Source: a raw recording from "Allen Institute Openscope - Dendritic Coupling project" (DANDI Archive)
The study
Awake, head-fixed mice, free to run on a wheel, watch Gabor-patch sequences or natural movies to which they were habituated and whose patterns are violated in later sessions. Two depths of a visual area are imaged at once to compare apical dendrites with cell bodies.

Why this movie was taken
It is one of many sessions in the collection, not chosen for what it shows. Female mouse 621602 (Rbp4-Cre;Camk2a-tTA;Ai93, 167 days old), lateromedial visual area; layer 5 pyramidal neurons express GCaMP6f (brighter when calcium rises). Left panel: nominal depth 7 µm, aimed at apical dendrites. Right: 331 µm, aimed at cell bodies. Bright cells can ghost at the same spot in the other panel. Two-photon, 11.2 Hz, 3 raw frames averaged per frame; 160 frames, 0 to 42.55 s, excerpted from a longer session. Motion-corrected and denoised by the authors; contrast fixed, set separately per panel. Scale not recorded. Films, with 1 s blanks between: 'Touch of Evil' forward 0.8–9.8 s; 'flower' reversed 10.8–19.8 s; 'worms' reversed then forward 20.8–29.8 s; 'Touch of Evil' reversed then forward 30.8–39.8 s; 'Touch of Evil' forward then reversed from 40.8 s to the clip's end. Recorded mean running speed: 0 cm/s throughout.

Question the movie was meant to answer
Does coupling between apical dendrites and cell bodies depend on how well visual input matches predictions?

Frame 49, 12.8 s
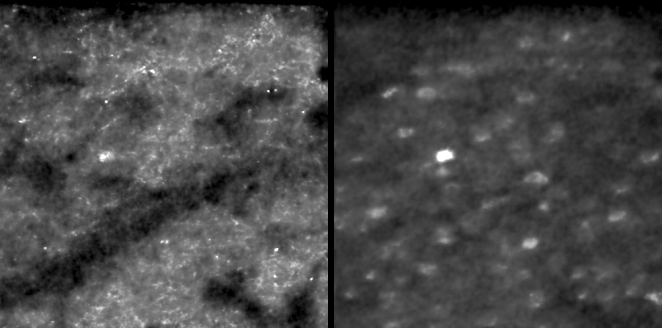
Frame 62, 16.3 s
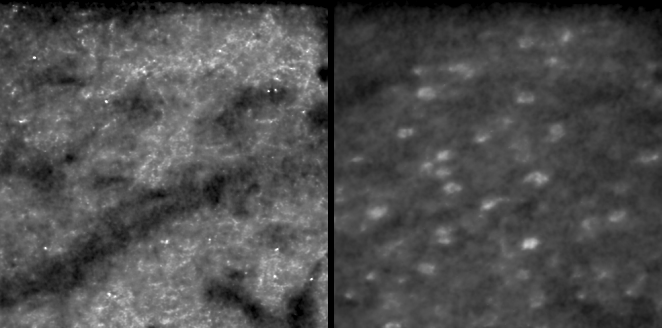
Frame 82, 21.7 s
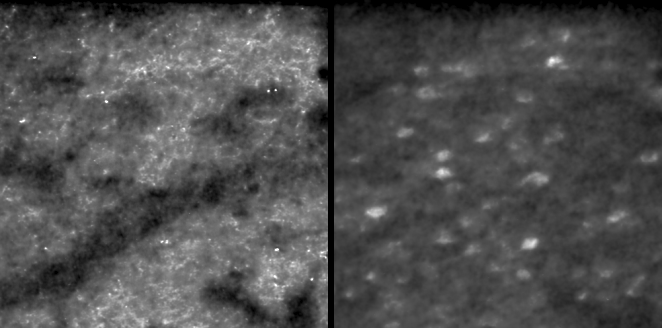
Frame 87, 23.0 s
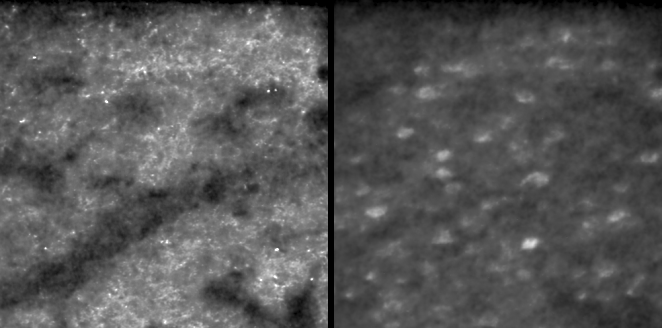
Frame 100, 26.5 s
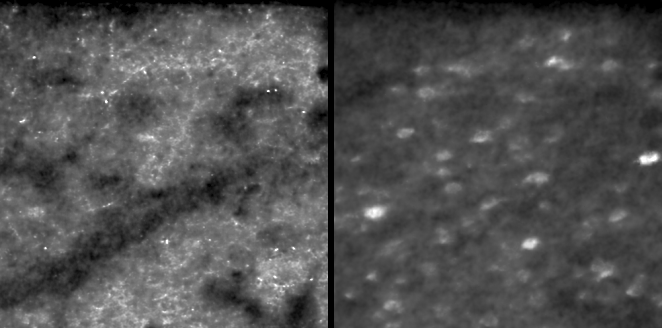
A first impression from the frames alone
Two distant somata fire together 1-2 s into two different reversed films, in what looks like the same order. Seen: at 12.0 s the corner soma is bright and the stacked upper soma is beginning to rise; the upper soma is extremely bright at 12.8-13.1 s. At 31.6 s a corner soma at the same position is bright again, and by 32.6 s the same upper soma flares while the corner cell is still visible. These times are about 1.2-2.3 s after the 'flower' reversed onset (10.8 s) and 0.8-1.8 s after the 'Touch of Evil' reversed onset (30.8 s). At comparable delays in the two forward-starting films (2.4 s and 42.5 s) the upper soma does not flare. In reversed 'worms' it is at most modestly bright (21.7-24.1 s). Inference: scene content differs between the two films, so a shared delay would fit a small ensemble linked to time since onset, or to reversed motion, better than tuning to one scene. With only two occurrences, chosen after viewing among many cells, chance remains quite possible. The earlier notes described both bouts but did not link them.

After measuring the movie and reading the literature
Two cells share timing in two reversed films
In a mouse watching film clips, two well-separated deep visual-cortex cells lit up in the same order shortly after two of three backward clips began, but no cell did so after all three, so nothing shows that backward playback or a fixed cell group is responsible.

The test that would decide this, aligning both cells to every film onset of the session, could not be run: the clip holds 480 of 44,123 raw frames, with three reversed and two forward starts. The tests that could be run mostly go against a reversal-linked group.

The brightenings are real. A cell at the lower right edge (C) and the top cell of a central-left stack (U), some 250 pixels apart, each gave a large calcium transient early in reversed 'flower' and reversed 'Touch of Evil'. They are the same two cells, far above noise, with no lateral shift beyond 0.2 pixel and no sign of axial movement. C led U by 0.34 s, then by 1.10 s: the order repeats, the interval does not, and a repeated order is an even chance.

The first reader missed two things. A third cell, D, followed U by about 1 s both times. And reversed 'worms' breaks the pattern: C was silent, U flared at or just before onset, D came late. So the count is 2 of 3 reversed starts and 0 of 2 forward starts; no cell of 49 fired within 2.5 s of all three reversed starts.

Against chance, evidence is mixed. Over all cell pairs, joint firing is as expected (4 against 3.9; 57 against 52.5), and a scan of film phases finds nothing (p 0.66). In the first 2.5 s after onset, three cells recur between the two films (p 0.013-0.017 over film pairs, checks, steady across detection settings). But that window was chosen after the event, other windows give 0.08-0.44, and without U and C the excess vanishes (p 0.22).

Nor need any real effect concern reversal. In another mouse three cells fired 1.1-1.8 s after 3 of 5 forward starts, though it ran at times. The same mouse next day, in a deeper plane, shared no cells among three reversed starts.

Data handling did not create the events. Averaging three frames limits timing to 0.27 s; the authors' denoising may explain slow ramps and blur onsets (inference); display clipping affects U's peak. Excerpting, however, could create an apparent pattern by leaving so few onsets.

Most likely, sparse cells overlapped by accident (60%); next, film start or arousal (25%); then a shared scene feature (9%); reversal last of the biological options (5%). All causes are inferred. The nearest opened paper, PMC8397750, reports sparse timed episodes in V1 during repeated movies; what is left here is one unexplained overlap. The record states no such result and no source paper was found.

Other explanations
1. Film-start-linked co-firing, whatever the playback direction (blank-to-movie transient, luminance, arousal): about 25%. For: p 0.013-0.017 over film pairs; U and D latencies repeat within about 0.1 s; in rec_15985468 three cells fire 1.1-1.8 s after 3 of 5 starts (worms-F, flower, worms-F). Against: C, U and D are silent at both forward starts here; C is silent and D is 1.3 s later at 'worms'; in rec_15985468 those cells skip the other 2 of 5 starts, and that mouse ran at times; rec_15983545 and rec_15983762 show no excess. Pupil data unavailable.
2. Shared scene feature in the openings of the two reversed clips: about 9%. For: sparse movie-locked episodes are known in V1 (PMC8397750). Untestable: film frames unavailable, and no film start repeats in the same direction until the final 1.75 s.
3. Response to reversed or unexpected playback: about 5%. For: 2 of 3 reversed against 0 of 2 forward starts. Against: 0 of 49 cells fire after all three; U rises at or before the third onset; 0 cells shared among the next day's reversed starts, and no early events after two of those three. Caveat: nominally 30 µm deeper, cells unmatched.
4. Artefact making the events: about 1%. Lateral and axial checks negative; soma-shaped transients with decay. Same-spot apical signals (r 0.56-0.84) fit ghosts in the other panel.

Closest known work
PMC8397750 (passages opened), the nearest: V1 excitatory neurons of awake mice give sparse, precisely timed episodes during repeated natural movies. Same: sparse calcium episodes during movies. Differs: repeats of identical clips; V1; no reversed clips. Left as new: only that two or three LM layer 5 cells overlapped at the start of two different reversed clips, which is not established as non-random.
PMC10860604 (passages opened): somata and apical dendrites, layers 2/3 and 5, respond differently to pattern-violating Gabors and to counter-flow. Same: Rbp4 line, OpenScope, expectation violation. Differs: V1, other stimuli, population statistics.
PMC8376248 (abstract opening only): coactive ensembles recur over weeks in mouse visual cortex. Differs: layer 2/3; no reversed-film claim in what was read.
PMC10192216 (keyword search only): predecessor data descriptor.

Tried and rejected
Could not be run: full-session alignment to every onset; film-frame and pupil analysis; cross-day tracking of U. Came out against the claim: all-pair co-firing, whole-film phase scan, leave-out of the discovered cells, the third reversed film, next-day reversed starts.
Rejected: different cells at the two times; lateral motion; axial motion by proxy; stack-neighbour bleed into U. Tracking in rec_15983545 and rec_15983618: global registration works (soma correlation peaks about 11-12 SD) but U matches poorly (r 0.34-0.35, displaced in one), so silence there proves nothing. Gabor movie rec_15984844 not opened: it has no film onsets.

